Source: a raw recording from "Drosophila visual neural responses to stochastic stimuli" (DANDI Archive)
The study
The authors image neurons of the motion-detection circuit in the optic lobe of living fruit flies during visual stimulation. They alter ion channel expression in single cell types to ask how the timing of excitatory and inhibitory inputs relates to the speed tuning of direction-selective T4 (light edges) and T5 (dark edges) cells.

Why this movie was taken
It is one of many recordings, from a female fly labelled T4T5_GC6f_Mi1, apparently a genetic control with the Mi1 driver and no manipulation. Two-photon imaging (930 nm) shows GCaMP6f in T4 and T5, brighter when calcium rises. Left: fluorescence, fixed contrast. Right: dF/F against each pixel's 25th percentile in this clip, -50.6% (black) to +297.4% (white), dim pixels damped. The clip covers the first 780 of 12762 raw frames, 0 to 59.69 s, four averaged per frame (about 0.31 s each, assuming 13 Hz; the series header says 3 Hz), so fast changes are blurred. Frames appear already motion-corrected, which can leave black margins and jumps. Stripes or uniform flicker are probably stray stimulus light. Scale, orientation and what was shown when are not recorded; the clip was not chosen for its content.

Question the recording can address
Does T4/T5 fluorescence change during this minute in a control fly, and if so where and when?

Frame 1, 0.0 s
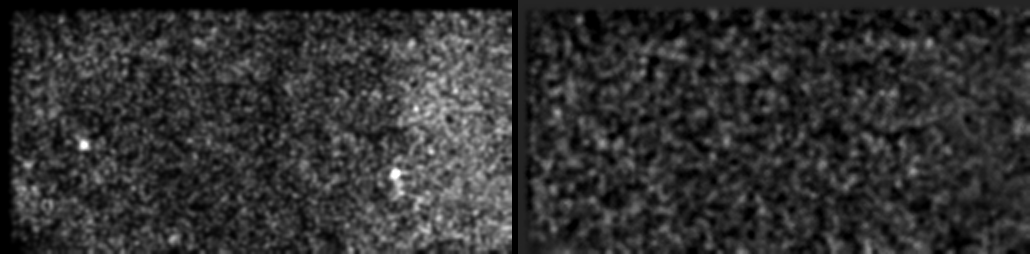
T4 and T5 neurons, the first strongly direction-selective cells in the fly's motion pathway, appear to be near rest here, with no coordinated calcium rise. In earlier work, T4 dendrites in the medulla were shown to compare inputs from neighbouring points in visual space to detect moving light edges, and T5 dendrites in the lobula do the same for dark edges. Both send axons to the lobula plate, where four layers each represent one direction of motion. Mi1 is a major excitatory input to T4. The wider study alters channels in single cell types to test how input timing sets speed tuning. This fly seems to carry the Mi1 driver without a manipulation, so it should show the normal response.

GCaMP6f is dim and grainy over most of the field and stronger along one side, probably where labelled T4/T5 processes are denser, though lobula plate layers cannot be identified. Two compact bright spots could be terminals or cell bodies with high calcium, or simply strong indicator expression. The dF/F map shows only fine mottling, even in the close-up, as expected from photon noise at low signal. It is smoother on the brighter side, where more photons are collected. Weak activity in single cells could still be hidden.

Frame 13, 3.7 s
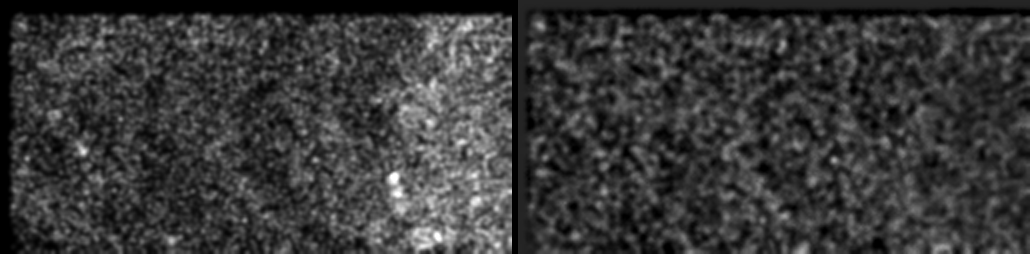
Most of the T4 and T5 population stays close to its baseline, with no calcium rise that spreads through the tissue. The dF/F mottling reshuffles from frame to frame, including in the middle of the field, as photon noise would, so it gives no sign of a coordinated response to motion.

The exception is the lower margin, where two neighbouring sites slowly brighten. One lies at the edge of the dense labelling and rises unsteadily by about 40% to 2.8 s before dropping back; the other lies just inside it and gains about 60%. Calcium may be building in a local group of processes there, but the gain is gradual and the brain is drifting at the same time, so a strongly labelled structure moving into focus is as likely.

The isolated bright spot in the dim region weakens over the first second, then fluctuates and is bright again at 3.4 s, while the spot beside the densely labelled side remains bright. Flicker of this kind, with the margins shifting, fits small structures moving partly out of and into focus. The lasting brightness of the second spot fits strong indicator expression or steadily high calcium better than a brief transient.

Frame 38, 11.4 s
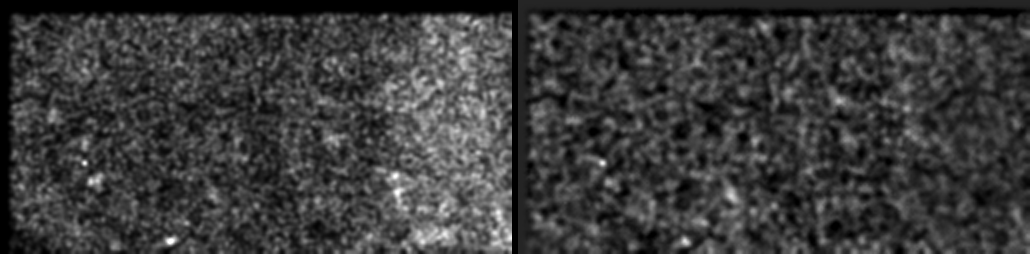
Small groups of T4/T5 processes probably became active one after another, then returned towards rest: the first likely calcium responses in this clip. By 4.9 s two separate patches had brightened in the dim tissue beside the dense labelling, in both fluorescence and dF/F. The one further from the dense labelling lasted to about 6.2 s. A group at the lower margin, on the edge of the dense labelling, then rose to nearly twice its quiet level at 6.2 to 6.8 s, eased, rose again at 8.6 to 8.9 s and was back at rest by 10.8 s. A neighbouring site just inside the dense labelling rose with it, by about 60%, so part of the bright tissue seems to take part. The rest of it barely changed.

The two margin sites fluctuate together while the compact spots do not follow them, which favours shared calcium activity over focus. The two patches are less certain, because they lie on labelled processes that focus could sharpen.

The visual stimulus may be visible indirectly. From about 8 s a weak glow grows across the field, as it does at the same time in other flies of this dataset, so it is probably stray light from a brightening screen. The patches at 4.9 s came before it, so a moving light edge is a poor explanation for them. Spontaneous activity, or a stimulus that adds no light, is possible.

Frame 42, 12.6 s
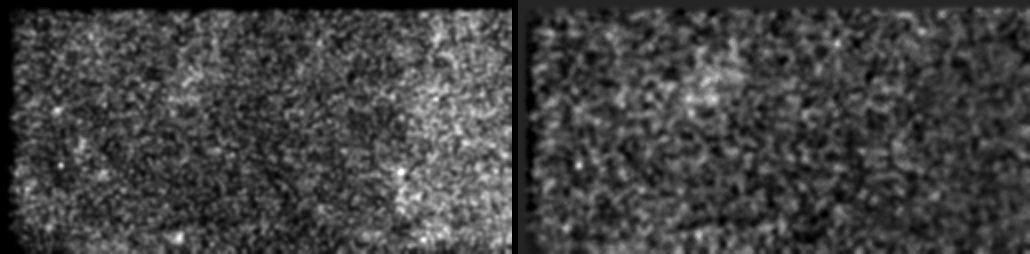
Calcium rises in one small group of T4/T5 processes after another, and the active site shifts steadily across the dim tissue, away from the lower margin, over about a second. A small spot at 11.4 s is followed by a bright focus with a short branch at 11.7 s, where fluorescence more than doubles, probably a strongly active terminal or dendrite. At 12.0 s a broader, weaker patch overlaps that place. Activity is faint and further along at 12.3 s, then clearer and further still at 12.6 s, when the starting area is back near baseline. By then it has crossed over two fifths of the imaged height.

The surrounding tissue does not travel with the patch, so a shift of the whole brain is an unlikely cause. The stray glow, which also reaches the tissue-free corner, climbs steeply at the same moment, so the screen was probably brightening. An ordered path during that change is what a light edge would produce as it crossed the receptive fields of retinotopically neighbouring cells, each recovering as the edge moved on. T4 is the type expected to respond to it, though the indicator cannot tell T4 from T5. In another Mi1 control fly of this dataset, activity also travels during the same brightening, which makes drifting material or chance unlikely.

The densely labelled tissue shows no matching response, so strong expression there does not predict activity.

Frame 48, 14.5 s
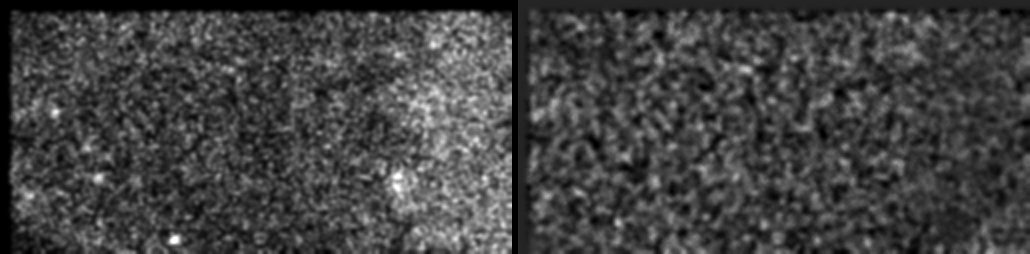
The active group of T4/T5 processes returns to baseline and no neighbouring group visibly takes over, so the travelling calcium event ends here. Its dF/F patch is weaker but still recognisable at 12.9 s, barely above the mottling at 13.2 s and gone by 13.5 s, fading with little further movement. A fall over roughly half a second is compatible with calcium clearance plus GCaMP6f's own decay, once the input has stopped. The stray glow stops climbing at about the same time, so the edge that probably drove the sequence seems to have finished crossing the screen.

The dim tissue is now brighter overall than at the start, by about a quarter, but the tissue-free corner gains as much light as the tissue does. This is stimulus light added to the image, and calcium itself shows no population-wide rise. The compact spots, one beside the dense labelling and another at the tissue's lower margin, stay bright in most frames yet raise little dF/F. That supports strong indicator expression or steady calcium there, with their flicker probably coming from noise and small focus shifts.

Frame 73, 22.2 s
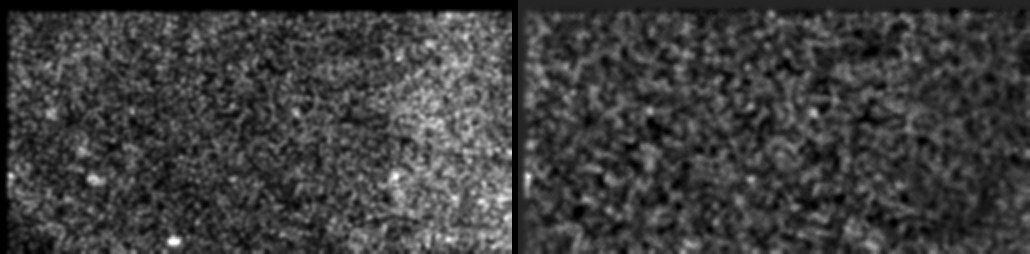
The T4/T5 population stays near baseline over these eight seconds, and neither the travelling event nor the earlier patches along the dense labelling recur. The stray stimulus light stays high and almost constant until about 20.5 s, so the screen was probably bright and still for most of this time. In other work, T4 and T5 respond to moving brightness increments and decrements respectively (PMC5582866), so silence under steady light is what a motion circuit should give. The light then starts to fall, with no clear response yet by 22.2 s.

Only isolated points stand out in dF/F, one in the dim tissue at 18.5 s and two or three more elsewhere at 20.9 s. Each is much smaller than the earlier patches and shows no sustained or spreading activity. They could be brief calcium rises in single processes, but photon noise or passing fluorescent material is at least as likely.

The compact spot beside the dense labelling sometimes resolves into two, and the one at the lower margin dims and recovers. These are probably distinct, strongly labelled structures moving slightly through focus, since shifting margins show the brain still moves.

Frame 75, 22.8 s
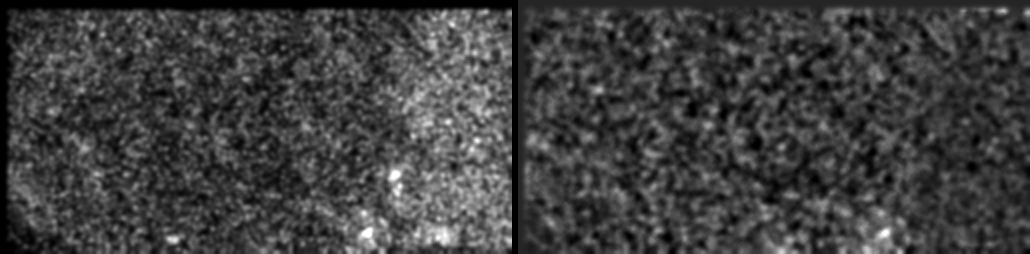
A group of T4/T5 processes at the tissue's lower margin, on the edge of the dense labelling, undergoes a calcium rise, ending the quiet of the last eight seconds. The site is only slightly raised at 22.5 s, then at 22.8 s a compact bright core with a weaker halo stands out in both fluorescence and dF/F, at nearly twice its quiet level. A second site just inside the dense labelling rises in the same frame by about a third. Its dF/F looks slight only because its resting fluorescence is high, and these are the two sites that rose together before 10 s, so it probably belongs to the same response. A fainter dF/F patch appears further along the same margin.

The rise, mostly within one 0.3 s frame, suits GCaMP6f following a burst of excitatory input. The stray stimulus light is falling, so the screen is probably darkening, and a dark edge reaching these cells' receptive fields would excite T5. That identity is a guess, since both types carry the indicator.

Focus change remains an alternative: the other lower-margin spot dims and a nearby tissue corner darkens in the same frame, although falling stimulus light would also darken the corner. Most of the population stays at baseline.

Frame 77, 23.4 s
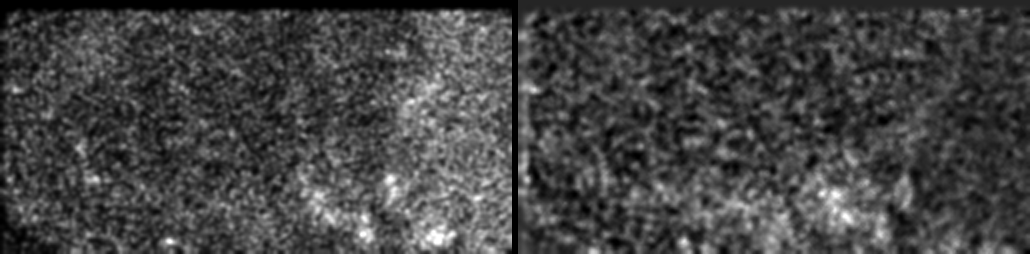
More groups of T4/T5 processes at the lower margin become active, so the rise that began at 22.8 s is now a multicellular calcium response advancing into the dim tissue. At 23.1 s the first site broadens and reaches its peak, and activity extends along the margin away from the dense labelling. By 23.4 s the strongest patch lies deeper in the dim tissue, at more than twice its quiet fluorescence, and the part along the margin has moved deeper too, while the first site weakens.

The brain shifts slightly at 23.4 s, but the activity moves several times further than the compact spot does, so displacement alone cannot explain it; focus change could still contribute. A broad band of cells moving off the margin together, while the screen darkens, fits a dark edge crossing retinotopic neighbours in turn. The raised strip beside the compact spot probably reflects the brain shift.

Within the dense labelling, the lower-margin site stays about 50% above its quiet level. Its rise with the neighbouring margin group makes calcium activity there the better explanation, even though its dF/F looks modest beside the dim tissue.

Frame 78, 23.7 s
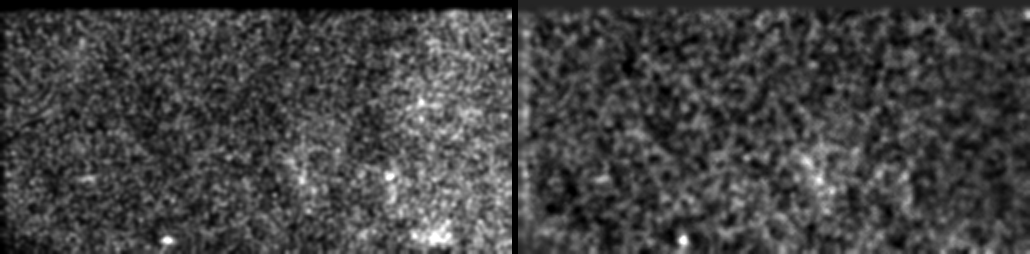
The active zone of T4/T5 processes moves deeper into the dim tissue while the groups activated first recover, so calcium activity is again travelling through the population. The original lower-margin site has lost most of its rise, and the strip along that margin is near baseline. The remaining dF/F forms a weaker, broken chain of foci, with its leading end further from both the margin and the dense labelling. That advance exceeds the small shift of the compact spot, so brain movement alone is a poor explanation. The order, away from the lower margin, matches the event near 12 s, although the stray light was rising then and is falling now. A light edge and later a dark edge moving the same way would recruit the same retinotopic map in the same order, with recovery behind as input ends and GCaMP6f decays.

The separate lower-margin spot brightens sharply in both fluorescence and dF/F. It dimmed as this episode began, so its return probably reflects refocusing, though a calcium rise is possible. The lower-margin site within the dense labelling is still more than 50% above its quiet level. It outlasts its neighbour by several frames, so its input may last longer or its calcium clear more slowly.

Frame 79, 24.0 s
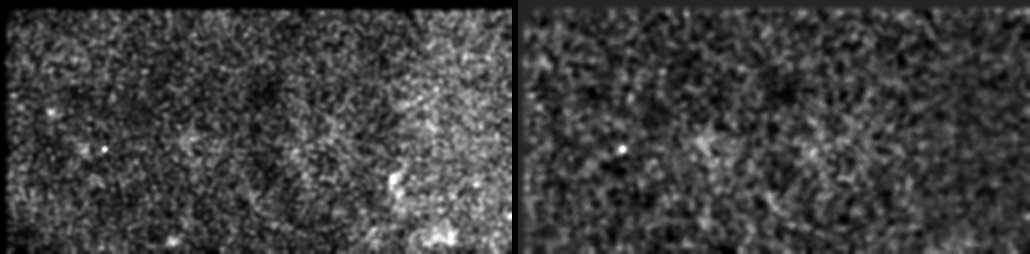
The calcium front in T4/T5 processes advances again and weakens. The chain active at 23.7 s has become a faint, diffuse patch a little further from the lower margin, while a group further from the dense labelling rises in both fluorescence and dF/F. The two lie at almost the same distance from the margin. The second group also continues the activity that left the margin at 23.1 s and was already deeper at 23.4 s, so both are probably parts of one broad front. The front has crossed roughly a third of the imaged height in about 0.9 s. A long dark edge sweeping the visual field would recruit retinotopic neighbours along such a line, and the stray light is still falling as that predicts. Cells between the two groups may lie outside this plane or be tuned to another direction.

A thin, curved process also appears between these groups and the lower margin, probably a neurite that gained calcium or came into focus. An isolated sharp point still further out appears in a single frame, so it could be one active terminal, passing fluorescent material or noise.

The brain shifts slightly again, and the lower-margin spot dims after its one-frame flash, which favours refocusing there. In the dense labelling, only the lower-margin site is clearly raised, and it is starting to fall.

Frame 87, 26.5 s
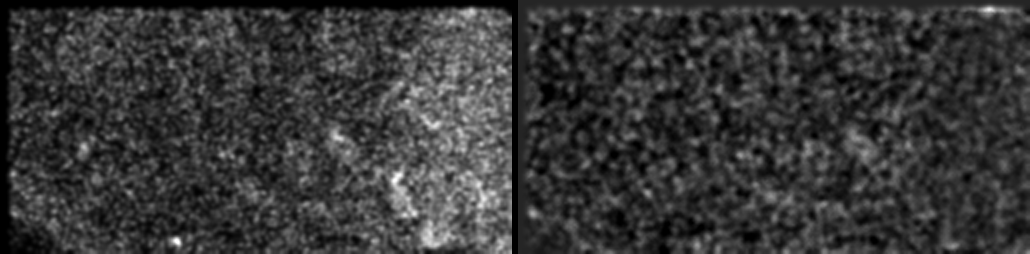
The travelling activity in the T4/T5 population dies out. The outer group is much weaker by 24.3 s, and by 25.2 s the dim tissue shows no moving active zone. The stray stimulus light falls through the same seconds and levels off near 26.5 s, so the edge has probably left the screen. Part of the dimming seen across the whole field is this loss of light, since the tissue-free corner darkens too.

Two stationary groups do not recover with the rest. One lies near the dense labelling and the other is an oblique process further from it, toward the lower margin. Both brighten as the front passes, at 23.4 to 24.0 s, and remain roughly 40 to 60% above their quiet level at 26.5 s. These places also held the patches of 4.9 s. Lasting calcium after the edge would be one explanation, perhaps from cells that stay excited in the dark. A lasting change of focus that brings labelled processes into the plane is at least as likely, because the compact structure beside the dense labelling also lengthens.

Thin neurites stand out at 25.5 s, close to the curved process seen at 24.0 s, after being indistinct between. Another one-frame sharp point appears at 24.9 s. The strip raised along the upper edge follows motion correction, not calcium.

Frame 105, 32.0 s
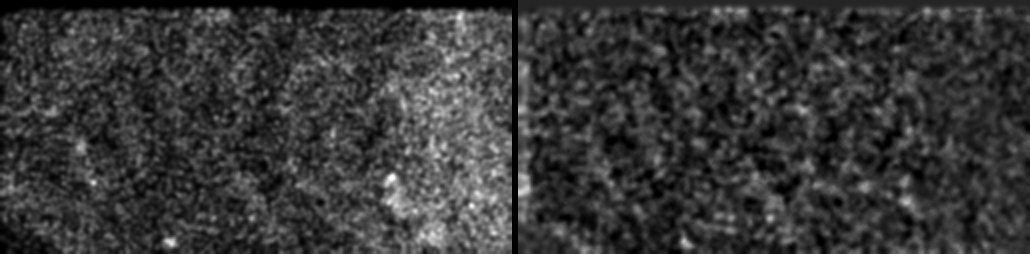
A stationary group of T4/T5 processes in the dim tissue, between the lower-margin spot and the dense labelling, brightens further and then partly declines. This oblique strip had stayed above its quiet level since the last travelling event. It steps up at 29.5 s to about twice that level, holds to 31.1 s and falls back at 31.4 s to the raised level it had before, where it remains at 32.0 s. Unlike the travelling events, this activity stays in place, and the stray stimulus light is low and steady, so a moving edge is an unlikely cause. A step lasting over a second outlives a single GCaMP6f transient, so any calcium input was probably sustained or repeated.

A focal shift is a strong alternative. The strip follows a labelled process that was also prominent near 5 s, when the brain was drifting as well, and the brain shifts again by 32.0 s. Sharpening of a strongly labelled process would stay in place in just this way.

The group near the dense labelling stays raised until about 28.6 s and fades by 28.9 s, then flickers weakly until 30.2 s, so it does not share the strip's time course. That difference argues against one focus change explaining both. The rest of the population stays near baseline.

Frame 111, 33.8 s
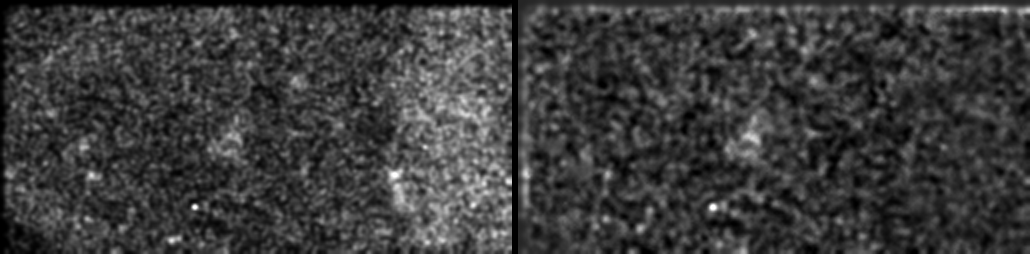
A group of T4/T5 processes in the middle of the dim tissue begins a new calcium response. It is near baseline at 33.5 s, then at 33.8 s forms a compact patch with a tapering extension in both fluorescence and dF/F, at about twice its quiet level. The compact spots beside the dense labelling and at the lower margin shift little in that frame, so sideways movement is an unlikely cause, though a change in focal depth could contribute. The stray stimulus light has begun to rise again, as it did before the event near 12 s, so a second light edge is probably crossing the screen. A rise within one 0.3 s frame suits T4 cells receiving fresh excitatory input as it arrives.

Weaker activity came earlier. The oblique strip brightens briefly at 32.3 s before fading, and fainter groups rise further from the lower margin, toward the upper edge, at 32.3 to 32.6 s. All are weak or lost by 32.9 s. If the faint upper groups were the first stage, activity would be moving toward the lower margin this time, but the gap of about a second leaves that uncertain.

The sharp point near the lower margin at 33.8 s resembles earlier one-frame points, so it could be one terminal, passing fluorescent material or noise. The dense labelling still shows no clear response.

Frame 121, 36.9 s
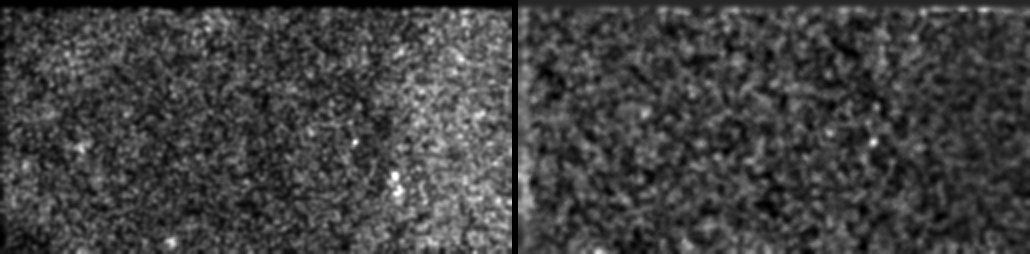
The calcium response in the T4/T5 population moves on before it ends. At 34.2 s the group active at 33.8 s has faded and a neighbouring group closer to the lower margin is bright in both fluorescence and dF/F, at more than twice its quiet level. The tissue shifts far less between these frames than the activity does, and mainly in another direction, so brain movement cannot account for it. Near 12 s and 23 s activity moved away from the lower margin, so the order is now opposite. The stray stimulus light is rising, and a light edge moving the other way across the same retinotopic cells would give this reversal. Other Mi1 control flies of this dataset show the same change of order at this time, which makes an accident of focus unlikely.

At 34.5 s only a faint oblique neurite remains, nearer the dense labelling, with a small slightly raised site close to that labelling. Both are lost by 34.8 s. A fall within about 0.6 s is compatible with brief input followed by calcium clearance and GCaMP6f decay, though some refocusing may help.

The population then stays quiet to 36.9 s while the light climbs to its plateau. The edge has probably left the receptive fields of the cells in this plane. The sharp point beside the dense labelling at 36.9 s remains ambiguous.

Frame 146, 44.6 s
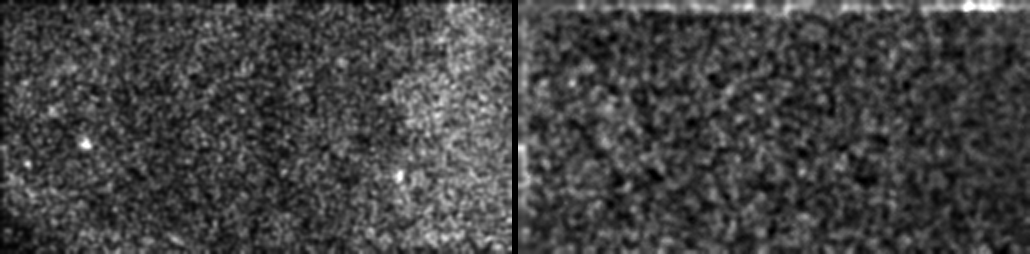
The T4/T5 population stays near baseline through 44.6 s, with no active group that builds, lasts or travels in any frame of this interval. The dF/F mottling reshuffles, and the dense labelling again shows no clear response. The stray stimulus light stays on a high, nearly constant plateau for almost all of this time, so the screen was probably bright with nothing moving on it. As between 14 and 20 s, T4/T5 cells are silent in steady light, which fits neurons driven by moving contrast more than by brightness itself. The dim tissue looks brighter than it did near 30 s only because this light adds to the image.

Single structures do change. A compact spot in the dim tissue, far from the dense labelling, is clearer at 43.4 s and bright at 44.6 s, with little dF/F. The lower-margin spot weakens over the same time, and the pair beside the dense labelling merges and separates again. Opposite changes in distant structures, with shifting margins, favour movement through focus over calcium activity. Another sharp point, seen only at 43.4 s, is as ambiguous as the earlier ones.

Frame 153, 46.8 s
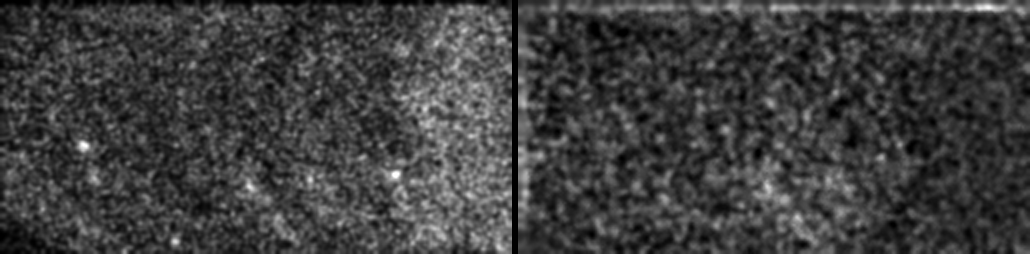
T4/T5 processes in the dim tissue enter another travelling calcium response, broader and weaker at first than the earlier ones. By 46.2 s dF/F is faintly raised over a wide zone in the middle of the tissue. The zone lies nearer the lower margin at 46.5 s, and by 46.8 s it is a clearer group of patches close to that margin, with short oblique processes brightening in fluorescence as the middle falls back. A slight rise near the upper edge at 45.2 s may be an earlier stage, but it barely exceeds the mottling.

The compact spots hardly move from 46.2 to 46.8 s, so sideways brain motion cannot explain the advance, though refocusing could sharpen the processes. Activity runs toward the lower margin, as at 34 s and opposite to the event near 23 s. The stray stimulus light is falling again, so a dark edge is probably crossing the screen in the direction of the preceding light edge. That would excite T5 neighbours in the reverse of their order near 23 s. In two other Mi1 control flies of this dataset, activity at this moment also runs opposite to their response near 24 s.

The dense labelling shows no matching rise yet.

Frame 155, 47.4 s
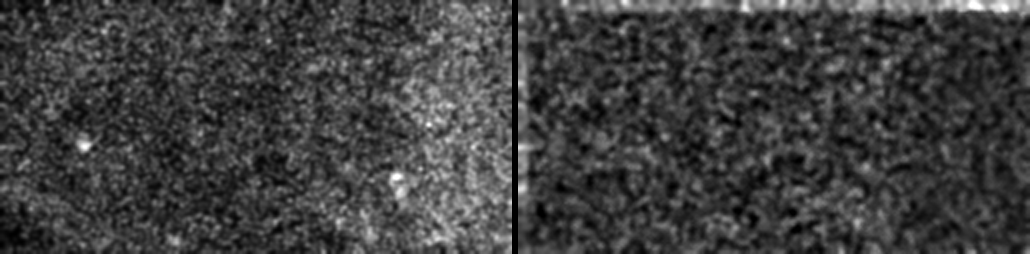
The travelling calcium response in T4/T5 processes moves on along the lower margin toward the dense labelling and weakens in the dim tissue. At 47.1 s the groups bright at 46.8 s have faded, and a broader patch is raised in both fluorescence and dF/F just short of the dense labelling. By 47.4 s a faint remnant persists there, and the margin site on the edge of the dense labelling is about a third above its quiet level. The neighbouring compact spot hardly moves from 46.8 to 47.1 s, so sideways brain motion cannot explain the advance.

The path now roughly reverses that of the event near 23 s, which began beside the dense labelling and moved deeper into the dim tissue. The stray stimulus light falls during both. Dark edges crossing the same retinotopic cells in opposite directions would account for both the shared timing and the reversed order.

The fall of the dim-tissue patch within one 0.3 s frame is quick for GCaMP6f decay alone. The margin widens, the compact spot resolves into two and the lower-margin spot dims, so refocusing probably contributed. The site inside the dense labelling that rose near 23 s is still near its quiet level.

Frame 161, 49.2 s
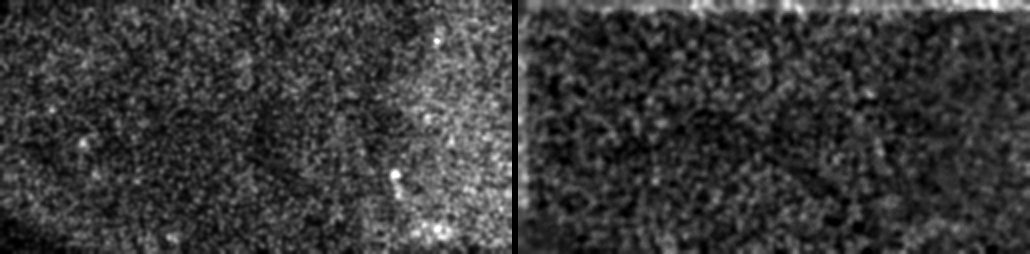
The travelling calcium response in T4/T5 processes finishes at the lower margin, on and inside the edge of the dense labelling. The dim tissue is back near baseline by 47.7 s. The margin site on the edge of the labelling then stays about 40 to 60% above its quiet level to 48.6 s, and the neighbouring site inside the labelling jumps at 48.0 s, peaks about 60% up at 48.6 s and is still raised at 49.2 s.

Near 23 s these two sites were the first to respond, before activity moved into the dim tissue. Now, with the order reversed, they are the last. That exchange is what two retinotopic groups at one end of an edge's path should show, and it favours calcium activity over strong expression alone. The slight dF/F reflects their high resting fluorescence. The brain shifted around 47.7 s, so refocusing may have added to the jump. The rest of the dense labelling changes little. The stray stimulus light reaches its low level by the end of this interval, so the dark edge has probably left the screen.

At 49.2 s an oblique zone in the middle of the dim tissue falls slightly in dF/F. In other work, T4/T5 receive inhibition that could lower calcium, but one frame cannot separate this from refocusing or noise. The new sharp point high in the dense labelling is equally ambiguous.

